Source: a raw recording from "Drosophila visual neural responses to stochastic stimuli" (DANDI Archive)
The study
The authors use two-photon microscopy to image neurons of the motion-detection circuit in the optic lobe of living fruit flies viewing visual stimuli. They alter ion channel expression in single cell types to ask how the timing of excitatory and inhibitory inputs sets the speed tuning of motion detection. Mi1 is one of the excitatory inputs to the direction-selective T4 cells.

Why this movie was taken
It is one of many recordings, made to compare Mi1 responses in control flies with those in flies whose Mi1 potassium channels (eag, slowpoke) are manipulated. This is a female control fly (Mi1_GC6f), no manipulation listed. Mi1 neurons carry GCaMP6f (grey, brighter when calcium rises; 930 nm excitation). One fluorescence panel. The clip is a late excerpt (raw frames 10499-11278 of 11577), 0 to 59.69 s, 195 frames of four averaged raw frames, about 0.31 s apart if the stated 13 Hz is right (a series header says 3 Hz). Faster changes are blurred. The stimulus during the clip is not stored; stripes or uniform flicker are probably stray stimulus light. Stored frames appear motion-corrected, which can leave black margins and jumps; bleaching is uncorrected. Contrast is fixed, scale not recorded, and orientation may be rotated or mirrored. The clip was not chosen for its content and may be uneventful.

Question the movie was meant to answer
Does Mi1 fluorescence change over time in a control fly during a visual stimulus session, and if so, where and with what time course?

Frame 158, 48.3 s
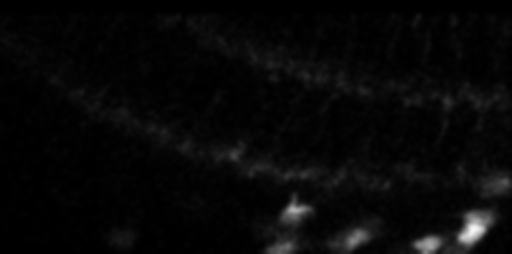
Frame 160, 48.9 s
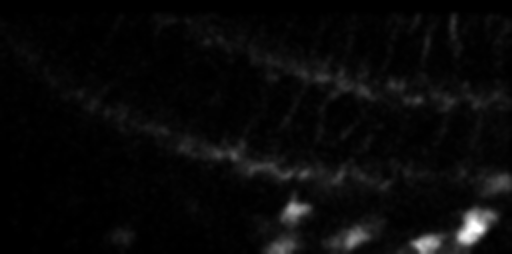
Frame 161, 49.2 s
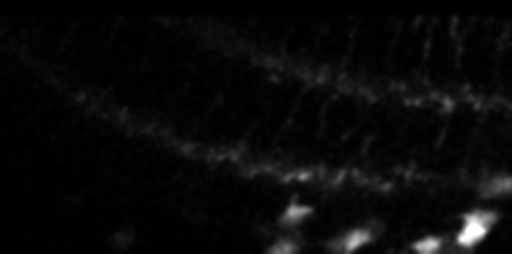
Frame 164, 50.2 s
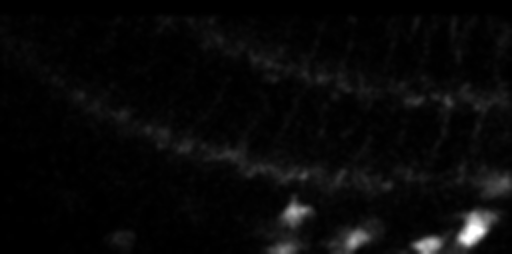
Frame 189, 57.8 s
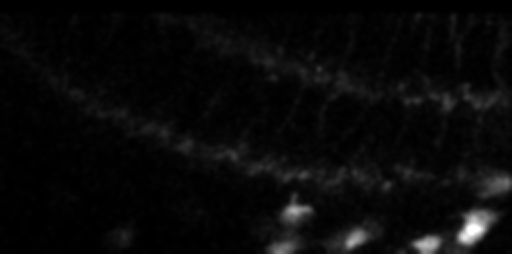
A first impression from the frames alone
Two ordered sweeps across Mi1 columns in the same direction, at different apparent speeds. Seen: near 48.6-49.5 s and again near 55.7-57 s, Mi1 arbors brighten in order toward the field edge in both layers. In the first sweep the leading columns are already dimming at 49.2 s as later ones peak. The second takes about a second, roughly twice as long. Established: neighbouring Mi1 cells view neighbouring points, so a moving bright edge should activate them in turn. Inference: an edge or bar shown at two speeds would explain both sweeps; spontaneous propagation remains possible because the stray display light shows no counterpart. If it is an edge, columns crossed in sequence give control Mi1 response width independently of flash timing.

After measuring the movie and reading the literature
Two same-direction sweeps across fly visual columns
In 2 of 7 bursts of activity in one fly, neighbouring columns of a visual neuron lit up one after another in the same direction within about a second, which a bright border moving across the fly's view would explain, but the stimulus is unknown and the claim that the two sweeps ran at clearly different speeds is not supported.

The tests that would identify the cause (stimulus log, darkness, unaveraged frames) could not be run, so what follows establishes order, not cause.

Mi1 cells repeat once per visual column and neighbours view neighbouring points (established). A bright border crossing the eye should light them in sequence. In this clip of one control fly, 2 of 7 population onsets, at frames 160 and 184, show that sequence in both layers and in the same direction. Only four onsets could be timed in every bin: these two, one at frame 124 that runs the opposite way (M1 rho -1.0, M5 only -0.6), and one at frame 34 without consistent order. Activity begins in M5 left of the nearest soma and travels to the right field edge. Half-rise time tracks position with rho 0.94-1.0 in bins about one column wide, and a whole-clip detector ranks these moments first in both layers. The shuffle test is liberal, since it also crossed threshold at a near-simultaneous flash in another movie.

Image handling is an unlikely source. Frame 160 does carry a 1.3-pixel shift, but shifting the mean image by the measured displacements changes bins by at most 2%, against 52-123% in unregistered data. Averaging four frames blurs timing to 0.31 s but cannot create order; excerpting cannot either, though it hides whether sweeps recur. Axial motion was not separately measured.

The twofold speed claim fails. Half-rise ratios are 1.16 in M5 and 1.33 in M1; peak-time ratios are 1.55 and 1.09. Equal-speed simulations span about 0.71-1.34 and twofold ones 1.37-3.00. The M1 interval excludes 1, so a modest difference remains open.

A moving bright border is the best explanation, by inference. Most bins stay raised afterwards, like the reported Mi1 light-onset response, but the leading M1 bin returns to 0.99 of baseline after sweep 1, so a single edge is less secure than a moving border in general. Assuming about 35-40 pixels per column and 4.8 degrees per ommatidium, the speed would be roughly 25-45 degrees per second. Dark areas were not perfectly flat at frame 184, yet showed no moving counterpart.

None of five other movies gives a convincing two-layer sweep; four were scored, one of them nearly silent. The nearest work I opened recorded Mi1 voltage during edges moving at 30 degrees per second and modelled column delays in this way (PMC8891015). The source paper was unreadable beyond its abstract. What remains new is one example of ordered columns imaged together, which retinotopy predicts.

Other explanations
1) Chance order within a stochastic pattern or slow scene change: about 10%. For: only 2 of 7 onsets; the study uses stochastic stimuli; the shuffle test is liberal (it crossed threshold at a flash in other4). Against: near-perfect order in both layers twice; but M1 and M5 are the same cells, so not independent.
2) Spontaneous propagation: about 5%. For: no clear stray-light counterpart. Against: transient and plateau resemble visual Mi1 responses; opposite order at frame 124. No dark recording, so untested.
3) Motion or focus: about 2%. For: frame 160, within sweep 1, has the largest lateral shift of its neighbours (0.5, 1.3 px). Against: moving the mean image by the measured shifts changes bins by at most 0.02 dF/F, while unregistered data show 0.52-1.23. Axial motion was not measured separately.
4) Scan skew or frame averaging: about 1%. For: none. Against: one raw frame is 0.077 s, an averaged one 0.31 s; spans are 0.56-0.84 s in column bins.
5) Stray-light flicker as the brightening: about 2%. For: dark areas are not perfectly flat; at frame 184 they reach 1.38 vs 1.23 (sd 0.07) and 1.73 vs 1.35 (sd 0.10, an area with faint neurites). Against: changes under 0.4 display units, not moving, far below the arbor rise.
Separate sub-claim, different stimulus speeds: about 25%; M1 half-rise CI and M5 peak ratio favour it, M5 half-rise and M1 peak do not.

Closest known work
Nearest opened: PMC8891015 (passages): patch recordings of T4 inputs including Mi1 to ON and OFF edges at 30 deg/s; its model times columns by delta-t = theta cos(phi)/v, the sequence expected here. Same: Mi1 and moving-edge timing. Differs: voltage, single cells, known stimulus. Left as new: only an example of several Mi1 columns imaged at once in order, with unknown stimulus.
PMC13211874 (passages): Mi1 GCaMP6f, flash transient then plateau, receptive fields from noise bars. Same: cell, indicator, response form. Differs: no column sweep in passages read.
PMC10673857 (passages): Mi1 calcium to expanding discs; no column sequence in passages read.
PMC5737883 (passages): T4/T5 imaging; discusses sustained Mi1 components.
PMC3466426 (not opened; abstract): blowfly medulla ensembles.

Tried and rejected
Lateral displacement as cause (displacement-only control at most 0.02 dF/F). Twofold speed difference. One common direction for all onsets (frame 124 reverses in M1). Repeat in five other movies. First detector script failed on formatting, rerun as a check. Late probe stimulus: Methods unavailable. Ten searches found no simultaneous ordered Mi1 column sweep and no adult spontaneous wave of this kind; search covers titles and abstracts only. Not possible: raw-rate timing, stimulus log, darkness.

